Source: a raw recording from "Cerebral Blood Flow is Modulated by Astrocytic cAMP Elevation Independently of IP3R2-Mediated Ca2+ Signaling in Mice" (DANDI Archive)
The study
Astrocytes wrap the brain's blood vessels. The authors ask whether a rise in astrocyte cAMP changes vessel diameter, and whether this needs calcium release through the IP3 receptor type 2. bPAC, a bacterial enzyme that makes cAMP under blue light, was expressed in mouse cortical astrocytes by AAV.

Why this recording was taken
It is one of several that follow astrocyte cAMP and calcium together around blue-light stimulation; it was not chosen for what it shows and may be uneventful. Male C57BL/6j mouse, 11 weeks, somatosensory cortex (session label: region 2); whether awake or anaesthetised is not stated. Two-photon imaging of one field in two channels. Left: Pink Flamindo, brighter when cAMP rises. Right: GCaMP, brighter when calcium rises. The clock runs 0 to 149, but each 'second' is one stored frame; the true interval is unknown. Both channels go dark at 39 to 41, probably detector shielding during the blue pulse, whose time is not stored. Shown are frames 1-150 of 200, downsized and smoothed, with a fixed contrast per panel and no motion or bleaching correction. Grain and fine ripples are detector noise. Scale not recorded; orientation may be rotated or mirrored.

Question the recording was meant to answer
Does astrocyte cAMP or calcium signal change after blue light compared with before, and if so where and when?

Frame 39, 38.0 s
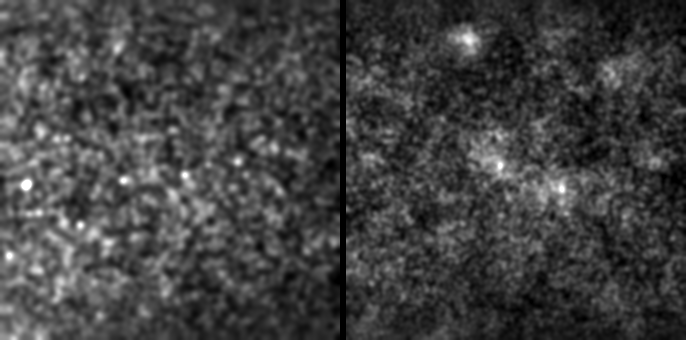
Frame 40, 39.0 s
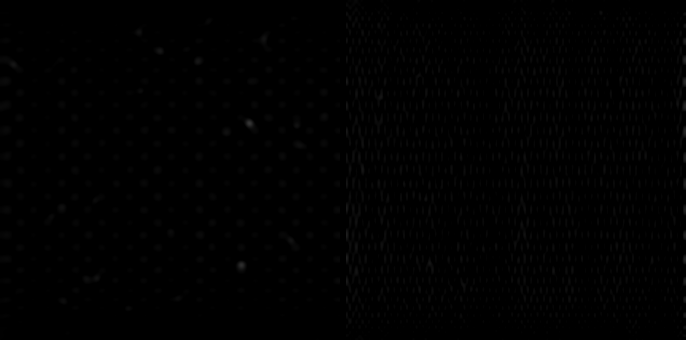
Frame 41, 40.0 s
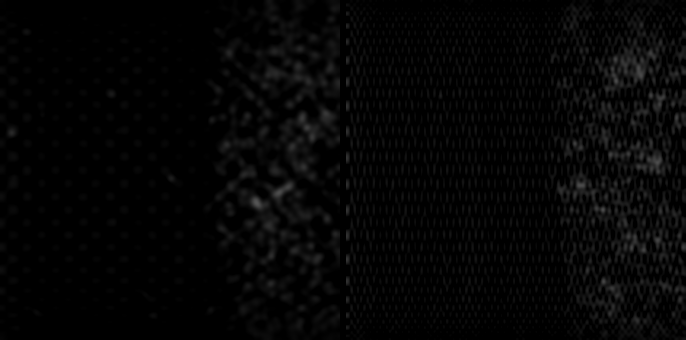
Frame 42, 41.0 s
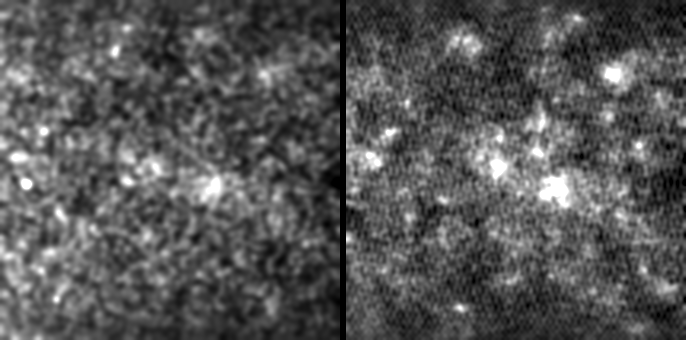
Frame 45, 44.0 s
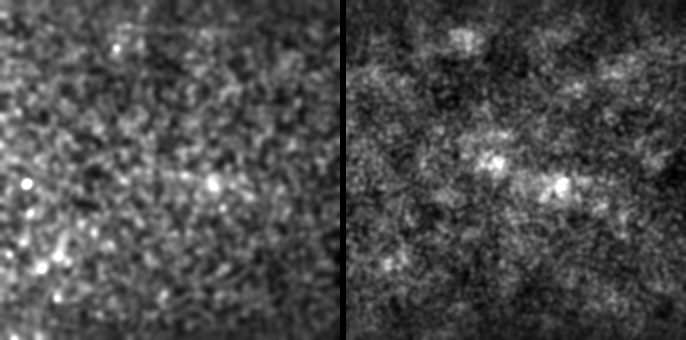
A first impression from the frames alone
Tissue-wide calcium elevation right after the blue pulse, with almost no cAMP signal to match. Frames: when the detectors recover, GCaMP averages about 1.8 times its pre-light level. It reaches about 1.9 at 42, 1.6 at 43 and 1.25 at 44, and is at baseline by 47. The brief Pink Flamindo rise is mostly what GCaMP bleed-through predicts. Knowledge: bPAC should make cAMP, and PKA can sensitise IP3 receptors. Inference: a cAMP rise too small or local for Pink Flamindo may be enough to release calcium. Alternatively, the light acts without bPAC, through arousal, heating or direct light effects. The gap hides the onset.

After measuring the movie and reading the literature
Brief astrocyte calcium surge after blue light
Right after a blue-light pulse, the calcium signal across the imaged patch of mouse cortex nearly doubled for a few frames while the cAMP signal rose only slightly; it happened in all five recordings tested, from about three mice, but without animals lacking the light-driven enzyme we cannot tell whether the enzyme or a startle-like reaction to the light caused it.

The cause of this calcium surge is untested: all five dual-channel movies have bPAC, and none is a light-off, bPAC-negative or drug control.

What is seen is solid. After the blue pulse GCaMP nearly doubles and is back at rest within about five frames: F/F0 is 1.77, 1.89, 1.60, 1.25 and 1.08 at frames 42-46, and 1.00 at 48. In the main movie 94% of tiles rise. It repeats in 5 of 5 recordings from about three mice, peaking at 1.74-2.43; no spontaneous rise exceeds 0.36 F0, against evoked rises of 0.75-1.43. The same places respond on repeat trials (partial r = 0.71 and 0.89). In the female (341) nothing happens on the first frame after the gap; patches join later and peak at the seventh. A detector rebound or photoactivated sensor would not wait. The other four peak at once, so that argument rests on one movie. Smoothing, resizing and averaging could blur the timing but not create the rise.

The left channel's fast rise is mostly leaked green light: its map copies calcium with slope 0.14-0.19 in all five movies, whatever Pink Flamindo's own brightness. But 'no cAMP' would be too strong. In 3 of 5 movies Pink Flamindo stays 4-5% up afterwards, above every null window; in the main movie GCaMP is then at baseline. In 2 of 5, including the second trial in the same mouse, it does not, though dimming could hide it.

What causes the calcium? For bPAC-made cAMP (about 32%): the light-locking and that residue. Against it: calcium is brief, while bPAC-made cAMP should outlast the light, and calcium rises where no residue is seen. For a sensory/arousal reaction to the light (about 45%): startle is known to give a large astrocyte calcium surge with no significant Pink Flamindo change (PMC6981284), and related authors report that blue light dilates vessels in awake control mice too (PMC10487464). Against it: the mice may have been anaesthetised, the immediate peaks in 346 and 344 are fast for noradrenaline, and spontaneous events in 348 match the evoked map only moderately. Direct light effects and off-target signal share most of the rest.

The nearest opened paper is PMC6981284; what remains new is only the same pattern after a blue pulse in bPAC mice. The source paper (PMC12260423) could not be opened; that it plots this signal is inferred from its title and design. The result is real but ordinary. The deciding test is the same pulse in mice with both sensors and no bPAC.

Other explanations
1. bPAC-made cAMP triggers calcium release (the reader's idea), about 32%. For: bPAC is present, the rise is time-locked in 5 of 5, and 3 of 5 keep a bleed-corrected Pink Flamindo residue of +4-5% above every null window. Against: calcium is over within about 5 frames; the residue is absent in 348 and 341 although their calcium rises 2.06- and 1.74-fold; the residue map follows GCaMP baseline as well as or better than Pink Flamindo baseline; no bPAC-negative control. The 348 and 341 negatives are weak: the tile fit there has a negative offset (-1.0 and -2.1 raw units), and 348 is also falling, so dimming could hide a small rise.
2. Direct effect of blue light or heat on tissue, without bPAC or behaviour, about 12%. For: immediate onset in 4 of 5. Against: in 341 there is almost no rise for about 3 frames, then patches join progressively.
3. GCaMP in neuronal processes or other off-target signal, about 8%. The record calls the indicators astrocytic and 341 shows astrocyte-like territories; cell type is not verified here.
4. GCaMP photoactivation, detector overshoot or shutter artefact, about 3%. Against: 341 at 0.99 on recovery, and raw Pink Flamindo at 1.01 and 1.02 on recovery in 348 and 341. The clear rejection rests on one movie with a late peak; the other four peak at the first or second frame.

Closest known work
Nearest opened: PMC6981284 (Oe et al. 2020; passages opened). Same sensors (Pink Flamindo with a green GCaMP) in cortical astrocytes; startle air puff gives large calcium without detectable cAMP. Same: calcium surge, nearly flat Pink Flamindo. Differs: air puff or noradrenergic axon stimulation, no bPAC. Left as new: only that a blue pulse in bPAC mice gives the same pattern, and the source paper may already show that.
PMC10487464 (Ozawa et al. 2023, co-authored by Vittani; passages opened): blue light with astrocyte opsin Opto-alpha1AR. Control awake mice show a similar vascular response to light, ascribed to visual sensing and startle. Differs: Gq opsin; its control result is vessel diameter, not calcium; calcium data are from anaesthetised mice.
PMC5544736 (Harada et al. 2017; passages opened): Pink Flamindo rises rapidly with bPAC in HeLa cells, blue light alone induces little increase; dual colour with G-GECO. Differs: cultured cells, no bPAC with calcium imaging.
PMC12554215 (DdPAC in cortical astrocytes; passages opened): PAC changes blood flow; its LTP does not need IP3R2. Differs: red light; no PAC-evoked calcium imaging in the passages read.
PMC13355343 (olfactory bulb astrocytes; abstract and passages): calcium feeds cAMP, the opposite direction.
PMC12260423: source paper, not openable.

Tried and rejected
Detector overshoot or GCaMP photoactivation: rejected mainly by 341. Motion or focus: shifts about 1 px or less in the main movie, under 0.5 px in 346, 344 and 341; 348 had a 4.8 px shift at its first recovered frame. Projection, averaging, excerpting: 3 px and 2 px smoothing, resizing, fixed contrast and 8-bit storage act alike on all frames and cannot make a rise confined to frames after the gap; the decoded range is not clipped enough to matter. Partly lit frames at about 1/8 intensity suggest each stored frame averages about 8 scans, which blurs onset and decay; it does not fix the interval, so no latency in seconds is claimed. Frames 151-200 were not seen. A fast cAMP rise in the peak window: mostly bleed-through. Bleed-through from spontaneous frames was too weak to stand alone (r = 0.15-0.26, slopes 0.09-0.21), so the slope comes from the evoked maps; a real cAMP rise with exactly the calcium pattern would be absorbed in it. Spontaneous events in 348 as a sign of shared arousal: only moderate match. My first draft suggested leftover calcium leakage for the late residue; a check rules that out for the main movie.

